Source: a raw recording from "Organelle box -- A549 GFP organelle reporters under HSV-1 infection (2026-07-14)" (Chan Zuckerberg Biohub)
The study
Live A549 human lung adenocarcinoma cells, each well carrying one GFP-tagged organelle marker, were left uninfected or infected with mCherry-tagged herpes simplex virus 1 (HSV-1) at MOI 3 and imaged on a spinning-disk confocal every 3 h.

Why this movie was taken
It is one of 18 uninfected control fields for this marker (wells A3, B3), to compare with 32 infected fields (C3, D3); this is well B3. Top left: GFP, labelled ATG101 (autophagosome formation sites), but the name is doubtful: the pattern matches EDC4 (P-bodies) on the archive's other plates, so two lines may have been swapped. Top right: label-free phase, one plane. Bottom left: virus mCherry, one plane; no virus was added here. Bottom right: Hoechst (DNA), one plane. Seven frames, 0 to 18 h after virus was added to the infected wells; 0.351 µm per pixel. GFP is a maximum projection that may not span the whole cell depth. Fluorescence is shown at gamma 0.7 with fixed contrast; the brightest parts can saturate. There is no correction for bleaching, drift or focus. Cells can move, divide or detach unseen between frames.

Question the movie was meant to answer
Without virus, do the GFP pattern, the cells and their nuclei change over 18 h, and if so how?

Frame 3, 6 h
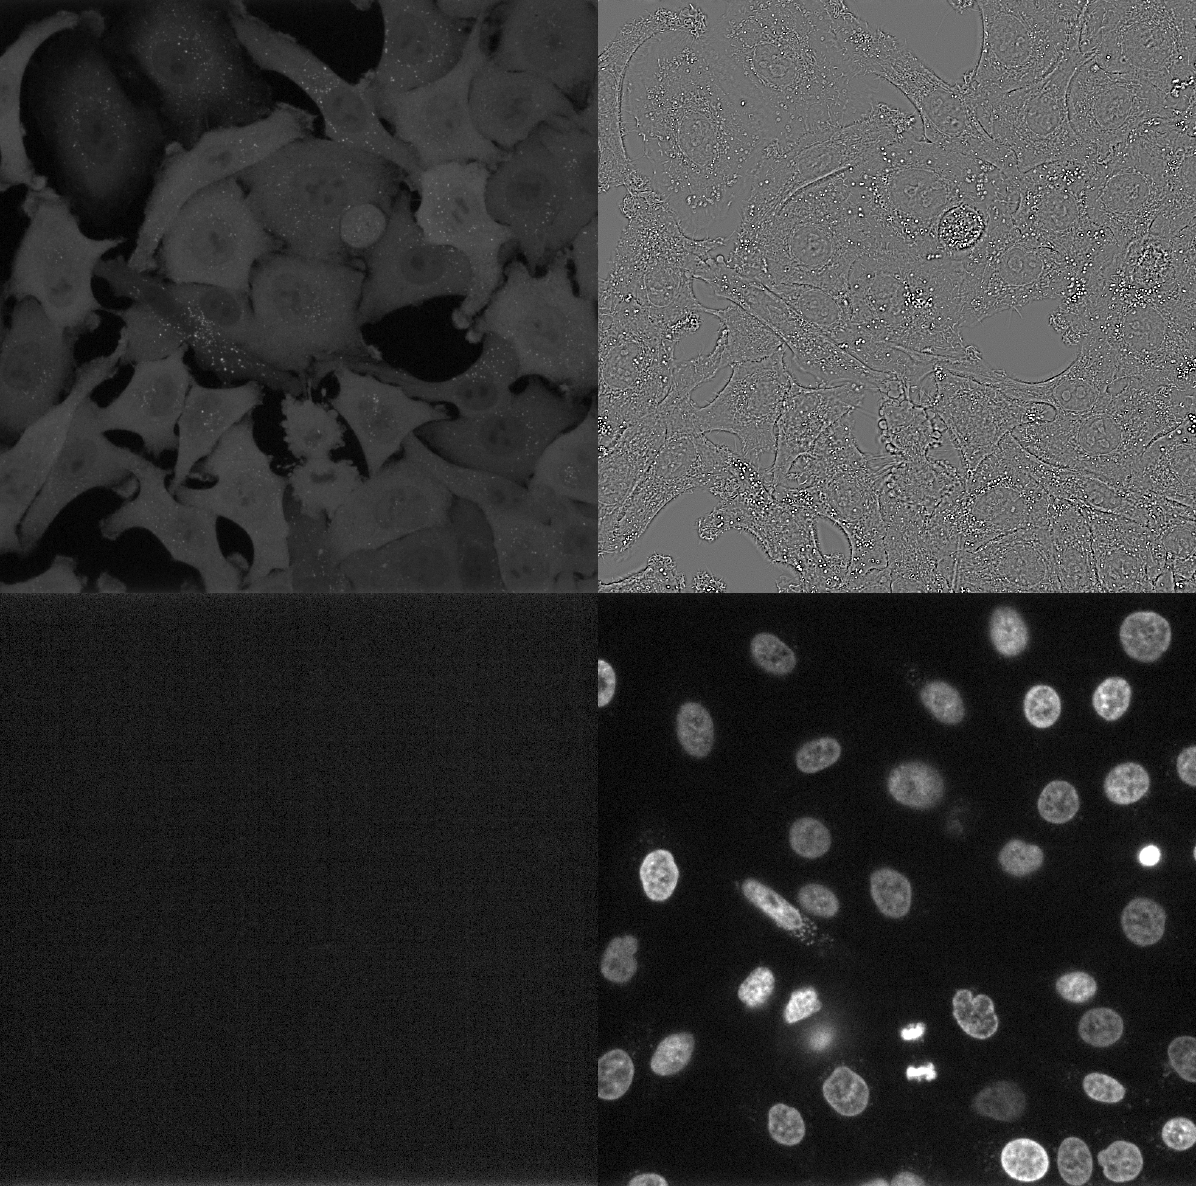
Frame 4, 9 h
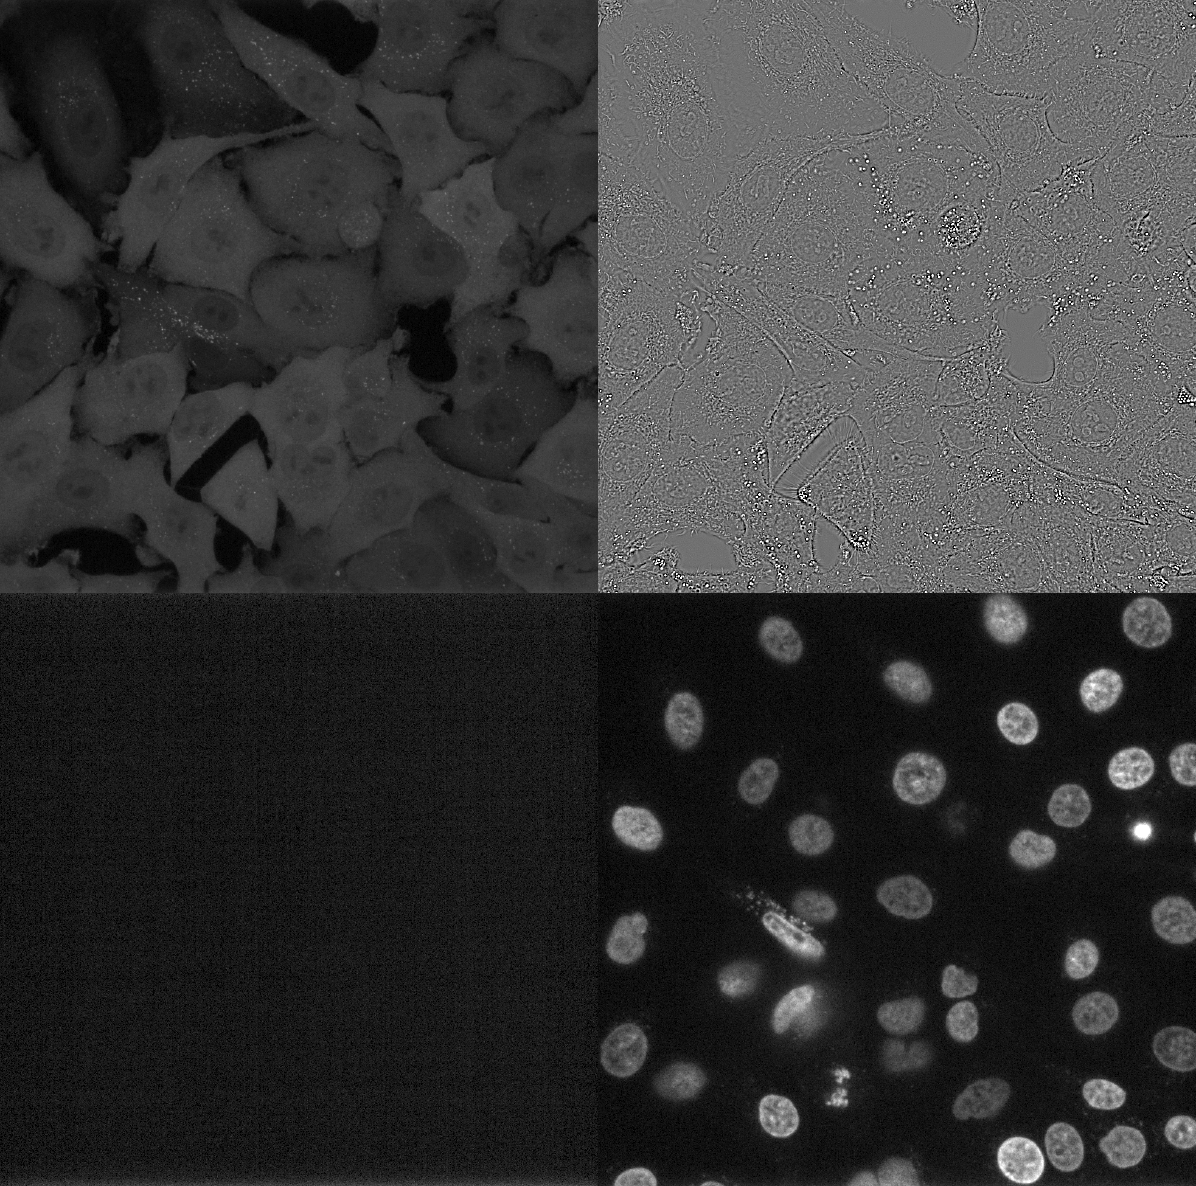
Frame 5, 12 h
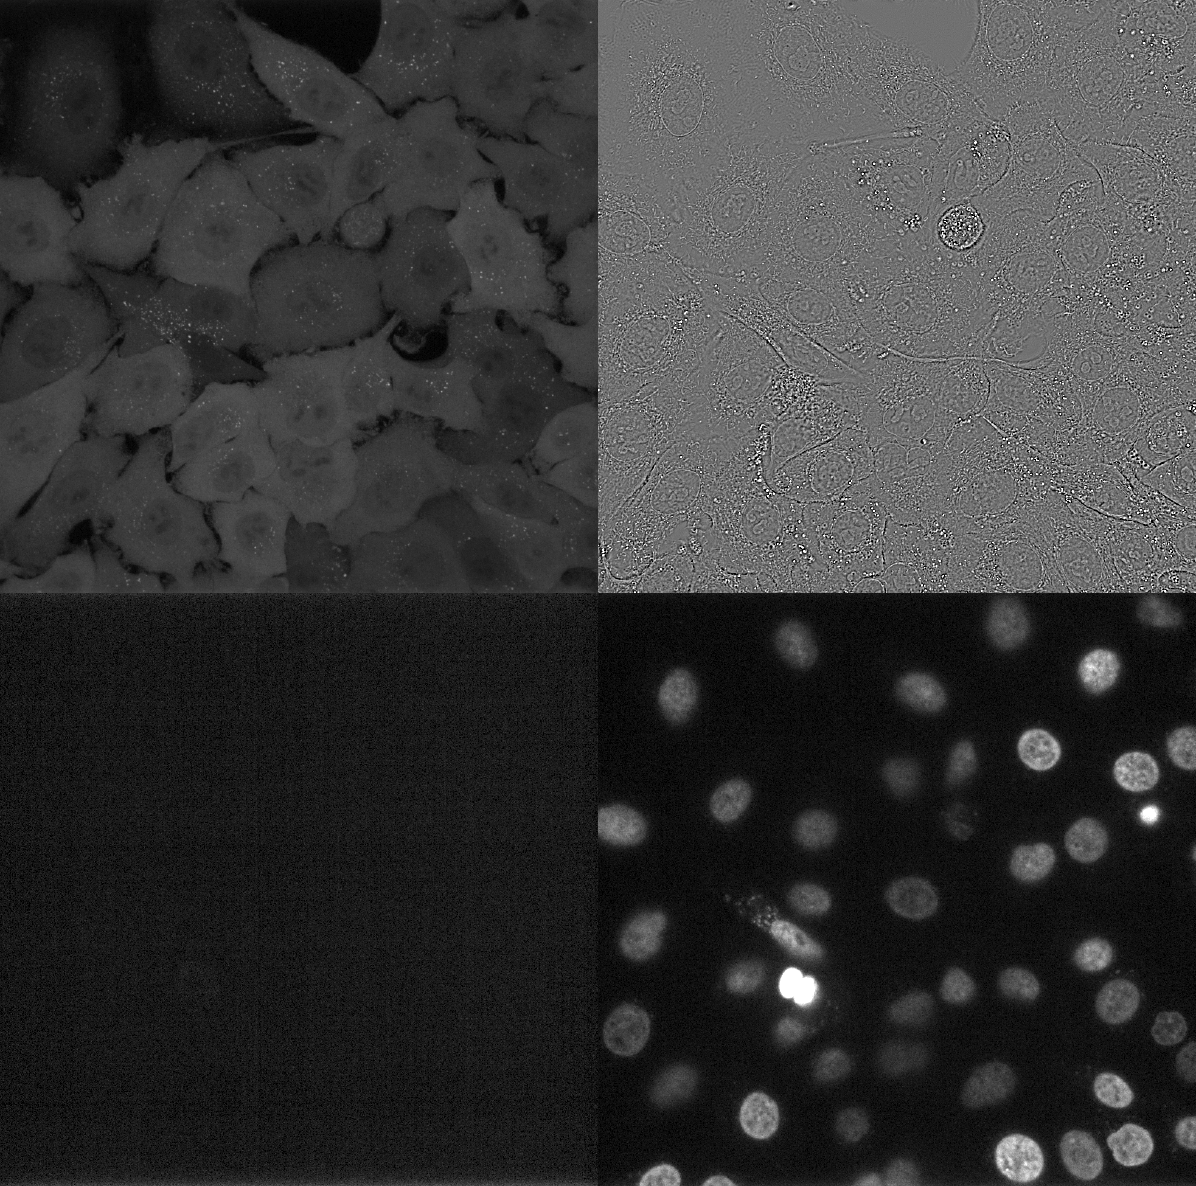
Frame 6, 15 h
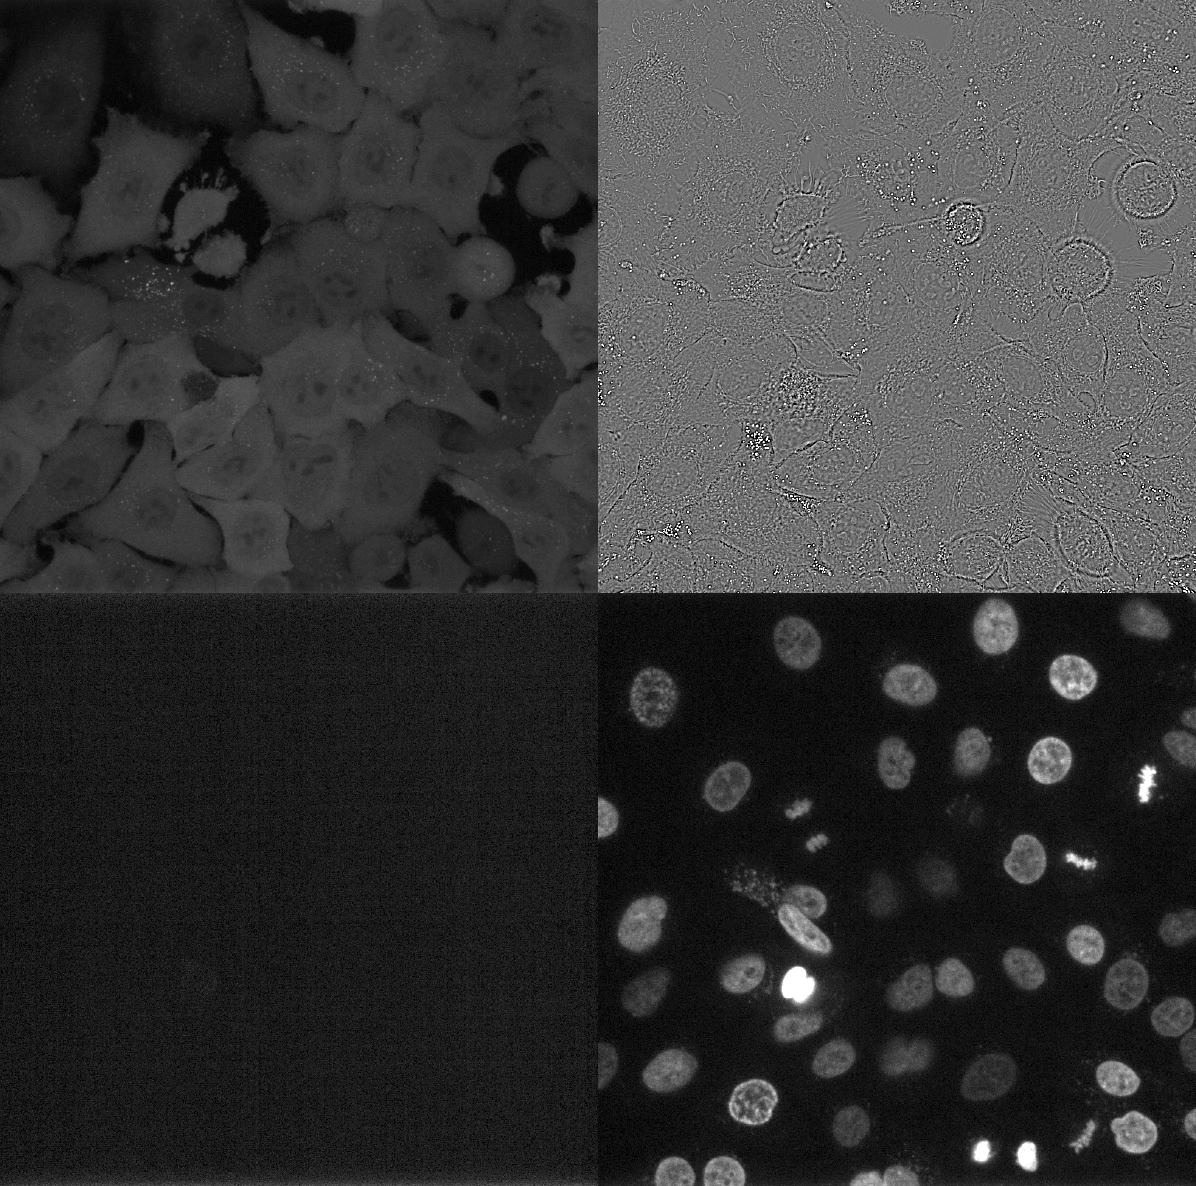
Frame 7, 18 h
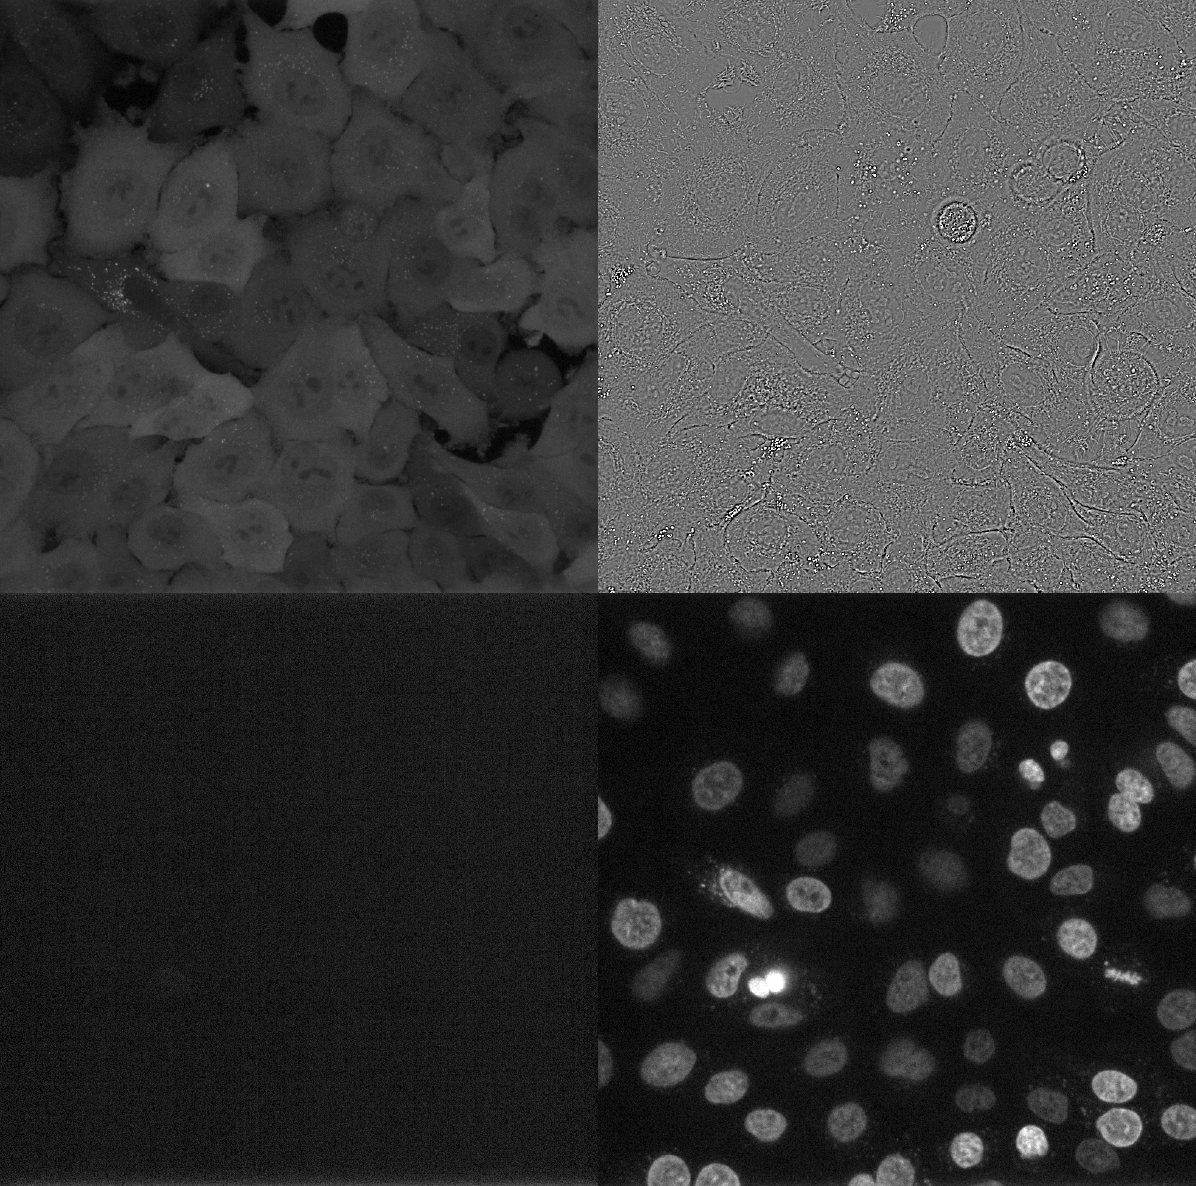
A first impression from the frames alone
Mitotic cells at similar stages differ in whether GFP foci persist. Seen: one plate-stage cell at 15 h and one at 18 h hold several foci around the chromatin, while two other plate cells at 15 h have almost none. Established: P-bodies in other human cells disassemble before mitosis (PMC3534667), and autophagy initiation is generally reported to be restrained in mitosis, so persistence is unexpected for either proposed marker. Inference: dissolution varies from cell to cell or with time within mitosis, some dots are another structure, or the projection misses foci in some tall cells.

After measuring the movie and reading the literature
Some dividing cells show bright dots, others few
In uninfected human lung cancer cells, five of nine cells in early or mid division still showed four or more bright dots of a GFP-tagged protein while four showed none to two, but starting numbers, chance, imaging depth or a different kind of dot could each explain the difference.

Untested first: what the dots are, whether the projection covers whole rounded cells, and how dots change minute by minute. No stain, full stack or undisputed EDC4 movie was available, and I did not outline whole cells before rounding.

The observation itself holds. After reversing the display gamma and counting spots against inverted noise peaks, plates B (15 h) and F (18 h) hold four and six bright foci; plates A and C (15 h) hold none and one (visible). C is not empty: about three dots can be seen. Over three uninfected fields from two wells, five of nine prometaphase or plate cells hold four or more bright foci and four hold none to two. Without the two 0 h cells, when all cells have more foci, it is three of seven. The contrast within one movie repeats in one of three other uninfected movies; one of those had no mitotic figure.

The cause is less clear. In all four traced cells the plate has fewer foci than about 3 h before (14→2, 24→7, 6→2, 22→8). But the earlier discs are larger and may include neighbours, foci per area fall clearly only in A, and a paired test gives p=0.125. So partial loss on entry is suggested, not shown. Retained fractions fit one common value (p=0.16-0.70), so a cell-specific dissolution switch is not needed; four cells cannot exclude it either. The number before rounding orders the plates at two thresholds but not at the strict one. Plates do not differ from interphase discs in mean count, and vary more only for bright foci, uncorrected.

The maximum projection could have produced part of this: missing depth could hide foci in A and C, and a neighbour's thin edge could add foci to B or F. The dots could also be partly lysosomal. Hoechst is raised at foci in three plates, and mCherry is slightly positive in 14 of 16 scored mitotic cells, though in three of the five high plates Hoechst is not raised.

The nearest paper opened is PMC3534667: in U2OS, P-bodies usually vanish around nuclear envelope breakdown, and Hedls bodies were not detectable in mitosis (n=10). For ATG101, PMC7138195 reports that autophagy initiation is repressed in mitosis. What is left as new is the count, five of nine A549 cells, for dots of unknown identity. I found no report of it in ten searches. The deciding test is full-depth imaging every few minutes of a verified EDC4 line, with DDX6 and LAMP1 stains.

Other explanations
1. Projection depth or overlap (about 18% as main cause): the maximum projection may not span tall cells, which could hide foci in A and C; it could also lay foci from a neighbour's thin edge over B or F. Not testable here.
2. True cell-to-cell difference in dissolution (about 12%): matches 5 high and 4 low cells; lineage test does not require it, nor exclude it.
3. Some or all dots are another structure, such as autofluorescent lysosomes (about 12%). For: Hoechst is raised at foci in 3 plates (F and field_A_3_3 at 0 h and 3 h; about 3-6 standard errors), and mCherry is slightly positive at foci in 14 of 16 scored mitotic cells, though each is within about 2 standard errors; weak autofluorescence or GFP bleed-through would give this. Against: Hoechst is not raised at foci in 3 of the 5 high plates (B, field_A_3_3 15 h, field_B_3_6 0 h). Hoechst is one plane and chromatin is near.
4. Noise or diffuse GFP (about 3%): rejected for B and F by the inverted-peak control; no correlation of count with diffuse level (Spearman p=0.54-0.73).
5. Time within mitosis: fewer bright foci in anaphase/telophase, but disc coverage confounds this; contained in the main explanation.

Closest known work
PMC3534667 (opened) is nearest: in U2OS, most P-bodies disappear during or minutes before nuclear envelope breakdown, 'occasionally' some minutes after; anti-Hedls (EDC4, established knowledge) bodies 7±3 in S/G2, not detectable in mitosis (n=10). Same: P-body number versus mitosis in human cells. Differs: here 5 of 9 A549 prometaphase/plate cells keep 4 or more bright dots, marker uncertain. What is left as new is only that count.
PMC7138195 (opened): autophagy initiation, by ATG13/WIPI2 puncta, is repressed in mitosis; relevant if the marker is ATG101.
PMC7282624 (abstract only): CDK1 phosphorylates ULK1-ATG13 in mitosis.
PMC3179929 (opened in passages): GW/P bodies at astrocyte centrosomes in interphase; no metaphase persistence in the passages read.
PMC4356155 and PMC9987799: opened, no match for mitosis.

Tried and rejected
First spot script returned nothing and was replaced. Spot/background contrast favours dim cells, including F and C, so absolute height and local noise were used. Anaphase/telophase disc counts are unreliable. The 0 h plates were left out of the pooled interphase comparison because interphase foci are far more numerous at 0 h (about 10 against 1-4 moderate per disc in those three fields), yet they are counted among the nine: without them it is 3 of 7 high. My first version said the projection could not add foci to B and F; that was wrong. It also leaned on loss at mitotic entry without giving density. The last literature search did not run; ten did.

